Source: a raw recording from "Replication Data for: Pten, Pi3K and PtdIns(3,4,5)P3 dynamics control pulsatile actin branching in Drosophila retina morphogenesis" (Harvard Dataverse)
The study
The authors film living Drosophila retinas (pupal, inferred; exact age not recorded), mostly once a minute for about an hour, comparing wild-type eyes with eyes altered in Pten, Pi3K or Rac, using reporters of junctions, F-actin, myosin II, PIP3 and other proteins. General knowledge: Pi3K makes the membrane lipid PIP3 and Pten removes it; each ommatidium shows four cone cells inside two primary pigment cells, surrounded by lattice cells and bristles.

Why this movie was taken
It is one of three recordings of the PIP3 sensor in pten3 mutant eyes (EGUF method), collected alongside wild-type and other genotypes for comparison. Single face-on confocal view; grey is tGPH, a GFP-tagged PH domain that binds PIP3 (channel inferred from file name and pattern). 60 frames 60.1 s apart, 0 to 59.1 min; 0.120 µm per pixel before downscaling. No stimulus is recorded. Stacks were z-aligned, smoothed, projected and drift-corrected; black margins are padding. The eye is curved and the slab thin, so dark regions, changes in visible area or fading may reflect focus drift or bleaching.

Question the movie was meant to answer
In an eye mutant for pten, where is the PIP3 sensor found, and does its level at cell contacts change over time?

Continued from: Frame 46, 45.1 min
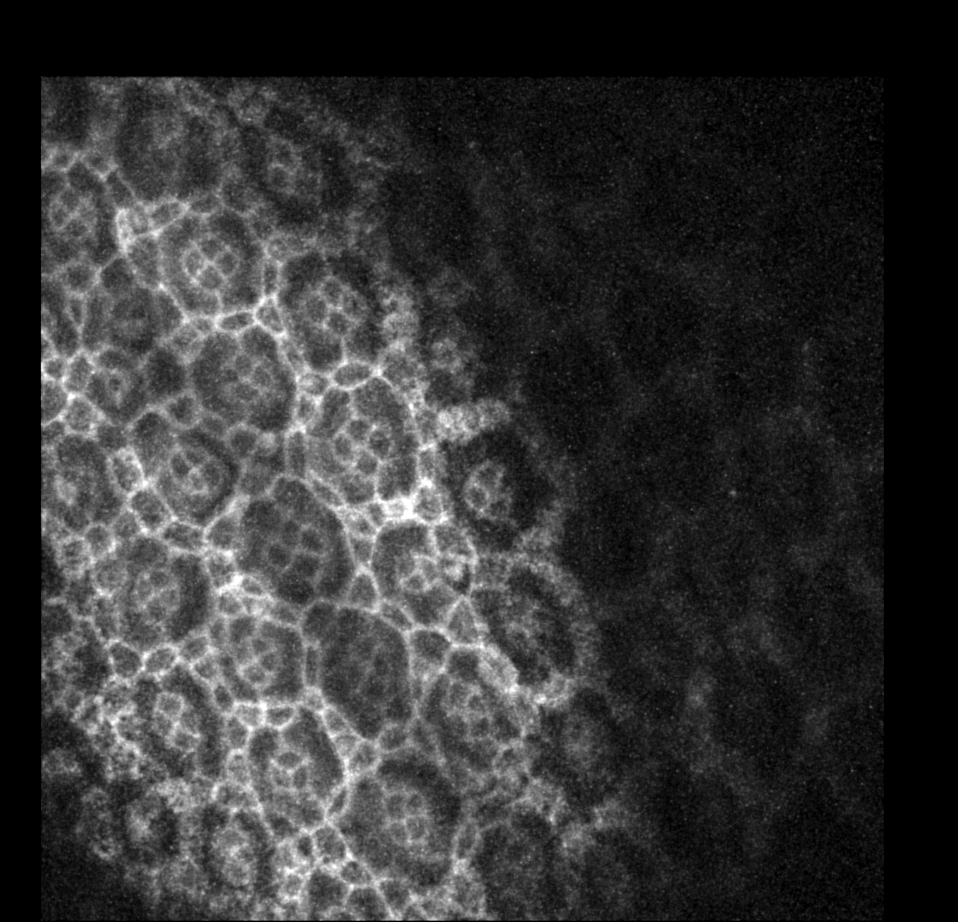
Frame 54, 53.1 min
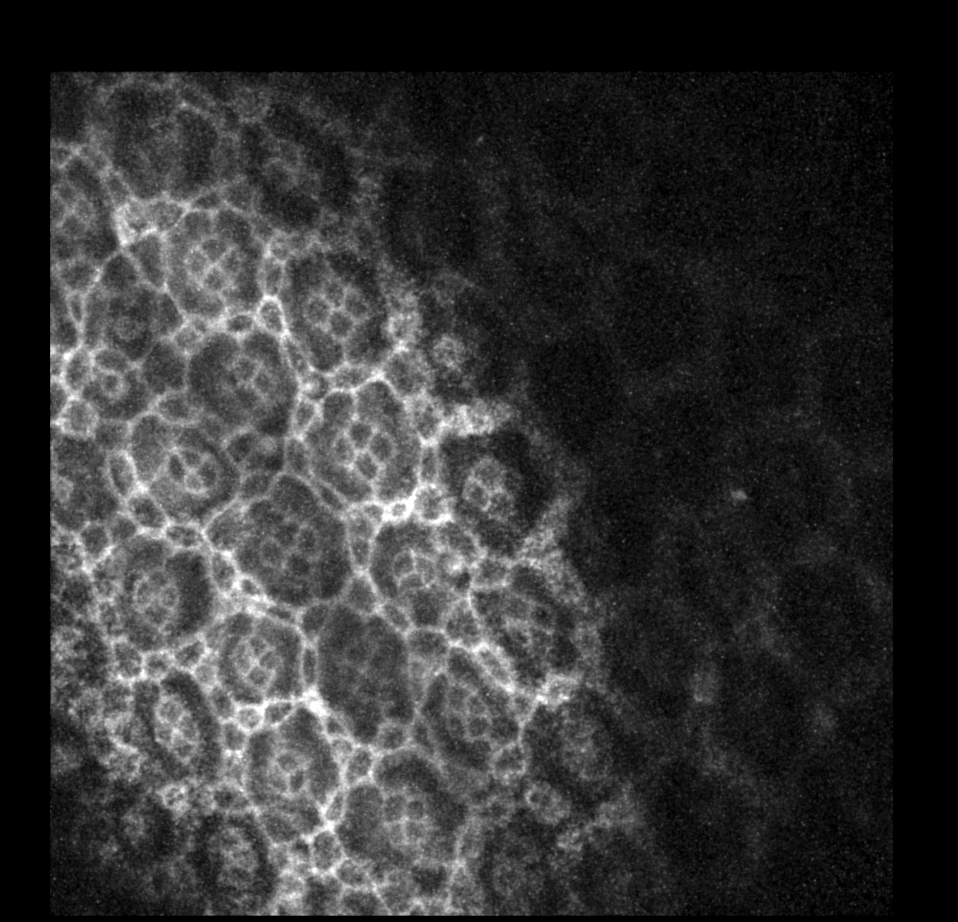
A small three-sided lattice cell closes most of its apical surface over these eight minutes. It fills the lattice corner where an ommatidium beside the lower of the two dim-centred ones meets its neighbours, and at 45 min it has a clear outline with a darker interior. The outline draws in from about 48 min, leaving a pinhole by 50 to 52 min and about a third of the starting profile by 53 min. As it shrinks, the corner becomes the most tGPH-rich spot nearby, rising from about 1.3 to 1.6 times the contacts around it. Membrane gathered into a smaller perimeter would produce this without a change in PIP3, although a local PIP3 rise could accompany the constriction. Its neighbours keep their outlines, so a regional change of section does not explain it. The cell could be contracting temporarily or leaving the surface; in the pupal retina, surplus lattice cells are removed by apoptosis (PMC3152562), but no death marker is present here.

Other lattice and cone cells keep PIP3 on most resolvable contacts. The row of very small cells stays tGPH-rich, and one retains an open interior, arguing against steady constriction there. Cone crosses in both dim-centred ommatidia appear near 49 min and fade again, while outlines beside the dark band emerge from haze, fitting a shifting section better than tissue-wide PIP3 change.

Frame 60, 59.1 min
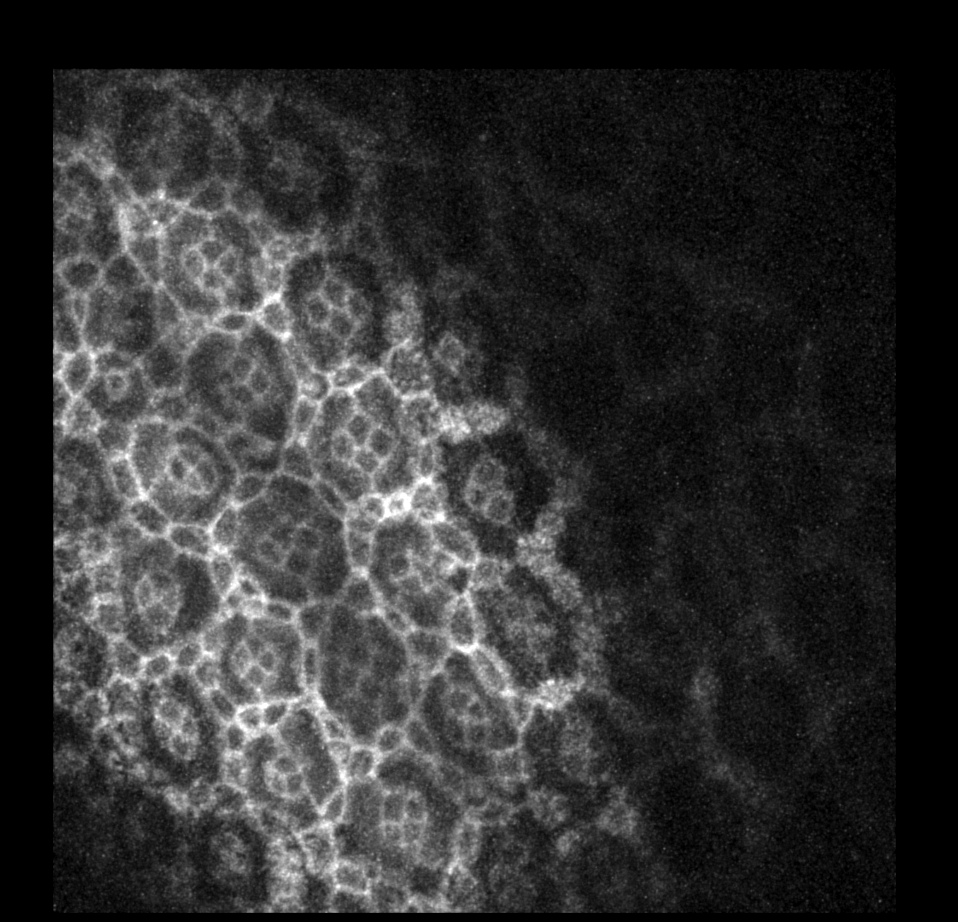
The small three-sided lattice cell finishes closing, and its tGPH accumulation then disperses. Its interior can no longer be seen at 54 to 55 min, when the corner is a solid bright wedge; the wedge thins from 56 min and by 58 to 59 min is close to an ordinary junction, while the contact along the adjoining ommatidium stays bright. The order, profile shrinking first, signal peaking at closure and then falling, suits membrane gathering and then being cleared or carried below the section. A PIP3 burst during the constriction remains possible. No clear outline has returned by the end, though a faint pale gap in the last minutes could be a remnant or a reopening, so removal from the epithelium is not established. The small outlined cells beside the corner were already its neighbours.

The row of very small cells stays tGPH-rich to the end, and the ommatidia keep their neighbours. Overall, PIP3 sensor marks most resolvable contacts throughout this mutant eye, with few candidate local fluctuations and no convincing tissue-wide change. A membrane marker would be needed to separate PIP3 from membrane density.

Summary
In the retinal epithelium, Pi3K makes PIP3 in the plasma membrane and Pten removes it. In other work, PIP3 is linked to the actin that expands contacts against actomyosin tension. In this pten mutant eye, tGPH outlines most resolvable contacts from 0 to 59.1 min, strongest among lattice cells and at their borders with primary cells, and thinner between cone cells. Ongoing Pi3K synthesis probably maintains this pool. Most ommatidia that can be followed keep their cone clusters and neighbours, but the lattice remodels in places. Beside the dark band, a contact between two lattice cells closes to a four-cell point by about 5 to 7 min, and a new contact between a third lattice cell and a primary cell grows from about 10 min and holds. Later, a small three-sided lattice cell shrinks from about 48 min and closes at 54 to 55 min; its corner is brightest at closure and fades by 58 to 59 min. One oval lattice cell brightens from about 26 min, peaks near 31 and becomes patchy by 38 min. A row of very small cells is tGPH-rich from the first minutes to the end. Far-side tissue fades extensively, with sharp steps at 22.0 and 45.1 min while the centre changes little, most simply through a shifting section across the curved eye.

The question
Partly answered. The location is clear: at 0.0, 21.0, 30.1, 45.1 and 59.1 min, tGPH marks most in-focus contacts of lattice, primary and cone cells, with some cytoplasmic signal. Cone-cone contacts are drawn clearly in all three pten recordings but hardly at all in two wild-type ones, which suggests that Pten normally keeps PIP3 low there, though age and depth are not matched. Change over time is less clear. In the well-focused centre the overall level stays within about a tenth for the hour, with no convincing tissue-wide rise or fall. The local rises are few. Those at the exchange point and the closing cell coincide with membranes crowding together; the oval ring (26 to 38 min) rises partly with its surroundings but fades while they stay bright, so it is the best candidate for a real PIP3 change. The contact pattern also resembles itself after 12 minutes more closely in the three pten recordings than in the two wild-type ones. That fits steadier PIP3 without Pten, but wild-type E-cadherin changes quickly too, so movement and focus may account for it. Absolute levels cannot be compared between these movies, and small pulses cannot be excluded.

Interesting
First, lattice cells can still exchange neighbours and close their apical surfaces without Pten (0 to 16 and 48 to 55 min). I am fairly confident of both shape changes; the closing cell could be a surplus lattice cell leaving or one that contracts and reopens. Full z-stacks with a junction marker and a caspase reporter would tell, and counts against wild type would show whether Pten changes how often either happens.

Second, the row of very small cells stays tGPH-rich throughout. These cells could sustain more Pi3K activity, or simply pack more membrane into little area. I am confident of the persistence, not the cause. Ratioing tGPH to a neutral membrane marker, with a bristle-cell marker, would test this and the oval ring alike; Pi3K inhibition or 5-phosphatase knockdown should alter real pulses.

Third, the lattice is uneven, with bunched small cells between some ommatidia and few resolved between others, and one small ommatidium has a single ring-like central profile instead of a clear four-cone cluster (45.1, 59.1 min). Losing Pten might disturb cell number, sorting or growth, but wild-type recordings also show bunched lattice cells, so a stage before surplus cells are removed could explain that part, and an oblique section could hide cones. My confidence is moderate for the unevenness and low for the missing cones. Junction staining with cone-cell markers in staged eyes would test it.

